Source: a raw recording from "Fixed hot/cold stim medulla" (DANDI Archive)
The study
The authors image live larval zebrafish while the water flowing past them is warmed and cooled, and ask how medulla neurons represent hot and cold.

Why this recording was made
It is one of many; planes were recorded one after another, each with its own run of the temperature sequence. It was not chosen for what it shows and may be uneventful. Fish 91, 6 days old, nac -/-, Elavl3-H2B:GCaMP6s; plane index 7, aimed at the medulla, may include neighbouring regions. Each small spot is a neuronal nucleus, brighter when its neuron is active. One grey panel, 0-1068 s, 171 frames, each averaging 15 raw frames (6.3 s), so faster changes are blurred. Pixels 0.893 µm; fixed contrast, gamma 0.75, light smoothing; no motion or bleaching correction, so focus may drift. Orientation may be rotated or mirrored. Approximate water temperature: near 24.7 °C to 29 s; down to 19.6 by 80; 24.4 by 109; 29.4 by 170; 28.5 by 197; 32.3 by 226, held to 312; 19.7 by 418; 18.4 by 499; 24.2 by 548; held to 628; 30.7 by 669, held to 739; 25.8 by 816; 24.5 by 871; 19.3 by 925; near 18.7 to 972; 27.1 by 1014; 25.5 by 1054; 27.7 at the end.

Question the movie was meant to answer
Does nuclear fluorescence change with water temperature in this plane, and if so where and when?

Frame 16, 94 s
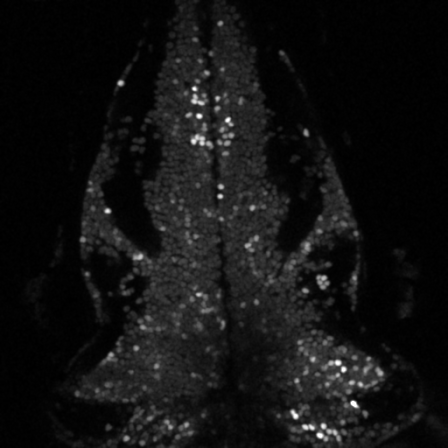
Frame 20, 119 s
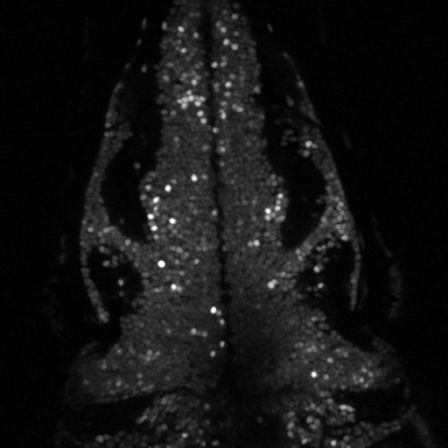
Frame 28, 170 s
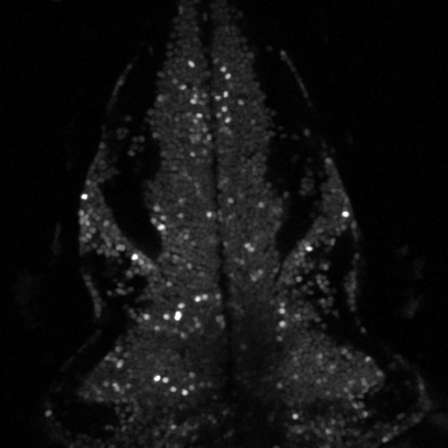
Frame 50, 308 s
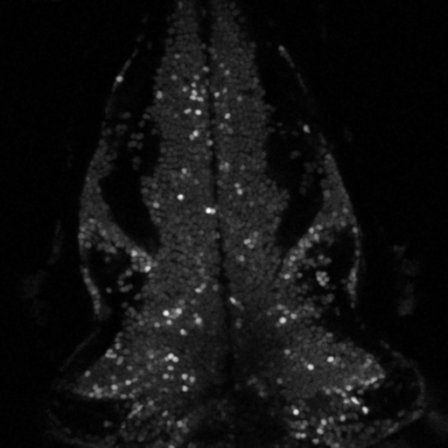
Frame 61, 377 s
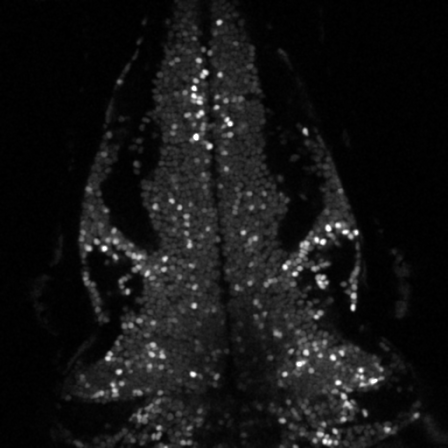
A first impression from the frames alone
A tiny one-sided midline group appears at the same place in all three cold periods. Seen: two bright nuclei lie at this spot at 88 s and are fading at 94 s. One is on by 408 s, two by 427 s, and bright cells persist there to 521 s. A tight oblique row of two to three is on from 924-942 s to 980 s. The notes link only the second and third cold periods; the sheets suggest the first also recruited this site. No matching group appears across the midline. While the wings fade in sustained cold, this group stays bright, and it is dim or absent in hot and near-neutral frames. Inference: these may be a few identifiable neurons holding a cold-state signal, with onset near 20-22 °C. Caveats: identity across drift is judged by position only, hot and neutral frames are often at another depth, and a plane tilted left to right could hide a partner.

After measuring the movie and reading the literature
One hindbrain nucleus tracks cold in three coolings
In one plane of one larval zebrafish, one hindbrain nucleus lit up in 3 of 3 cold periods and stayed dark in milder water at the same focus; its neighbour also lit in the cold but sometimes in warm water too, and a dimmer cold-active nucleus lies across the midline.

What could not be tested comes first: no opened movie shows these nuclei at another depth or in another fish, tail movement was not recorded, and during most hot-plateau frames the focus shows a different layer.

The first reader described two to three nuclei on one side that switch on in all three cold periods. The position does repeat: two touching nuclei keep their centroids to half a pixel across 3 of 3 coolings. But only one of the three, B, is cold-on in 3 of 3 periods and low in milder water at matched focus: about 8 times background below 20.5 °C and 1.1-1.2 above 24 °C. Its neighbour A also lights at about 30 °C and early in the first cooling, at the same spot within 2 pixels. C joins in 1 of 3 cold periods, beside a movement streak. B's own site has one warm exception, at frame 28, when focus match was poor; I cannot assign it.

B follows how cold the water is more than how fast it cools: cold level explains unique variance (0.165 of R2) and cooling rate almost none (0.002) in 93 focus-matched frames. This rests on three cold episodes. It outlasts most cold-active spots, at the 80-85% rank.

The opposite side is not empty. A dimmer nucleus, P, is on in 3 of 3 cold periods, 8-9 µm from B's mirror point. Chance closeness is 0.07 or 0.47 depending on selection, so it neither proves a pair nor leaves the one-sided claim standing.

My check also cut my own first reading. A loose selection found 121 cold-locked spots, but only 10 of 464 testable spots pass at matched focus, 5 on each side, B and P among them. B is thus one of a sparse set, and the wider population is not established independently of depth.

Could the processing have made this? Single-plane drift could make nuclei appear and disappear, and it probably explains many loose spots; it does not explain B on matched frames. The 6.3 s averages hide fast events and blend brief movements into C's onset. Fixed contrast saturates A and B, so persistence may be overstated, and it hid P.

The nearest opened work is Drosophila cold neurons with a steady rate set by cold level, and mouse cortical sustained cool cells. No source paper was found. What remains new is a location in larval zebrafish hindbrain. Cause and cell type are untested. Planes 6 and 8 of this fish are the next test.

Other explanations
1) Depth drift shows different nuclei in the cold. For: focus moves strongly with temperature; most loosely selected spots fail at matched focus; A's site lights in warm frames. Against, for B: surroundings match 0.6-0.76 in many frames at 24-31 °C where B is dim, and focus adds little in regression. Likely 0.05 for B. For A's warm signal: second nucleus above or below, or A itself; cannot tell. 
2) One-sided identifiable cold-state group. For: no equally bright cluster opposite; 0 of 10 strict mirror partners within 10 px. Against: P, 8-9 µm from the mirror point (chance 0.07 with the strict set, 0.47 with the loose set); one plane, one fish; lacking a partner is normal here. Likely 0.08. 
3) Movement or arousal. For: streaks at frames 82-83 and 148; C turns on at 147-148. Against, for B: it rises at frames 64-65 and 145-146, stays above 2x for about 130 s and 90 s, and shift and blur add at most 0.013 to R2. The tail was not recorded and averages are 6.3 s. Likely 0.1 for B, higher for C. 
4) Direct temperature effect on the indicator. Against: eightfold rise in B while the immediate surround stays at baseline. Likely <0.01.

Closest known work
PMC9358291 (opened by passages): nearest in kind. Drosophila larval CIII cold neurons have a peak that follows the rate of cooling and a steady rate that follows cold level. Same: a sustained cold-level signal. Differs: insect primary sensory neurons, spikes, colder stimuli. 
PMC9946826 (opened by passages): mouse posterior insular cortex has transient and sustained cool neurons. Same: central neurons with sustained cool responses. Differs: mammalian cortex, stimuli of seconds. 
PMC13121368 (opened by passages): only cites preoptic temperature navigation in zebrafish; no cold-cell map. 
Left as new: only the location, a paramedian rostral hindbrain nucleus in larval zebrafish. Hindbrain heat-coding papers known from memory were not returned by the searches, so they are a lead and not a test.

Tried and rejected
Finding the cells in fish-91 planes 0, 3 and 14 by texture: r=0.14-0.23, unusable. 'Many similar cells follow B' (60 of 783): largely withdrawn, 5 others at matched focus. 'A's warm signal is another nucleus': not supported, the peak is within 2 px of A. P as a proven pair: rejected, chance 0.07-0.47 by selection, and its symmetry distance depends on the axis. Mirror-partner rates depend on selection: 39% (loose), 13% (68 cells), 0 of 10 (strict). Not possible here: tail movement, neighbouring planes 6 and 8, the same group in other fish.

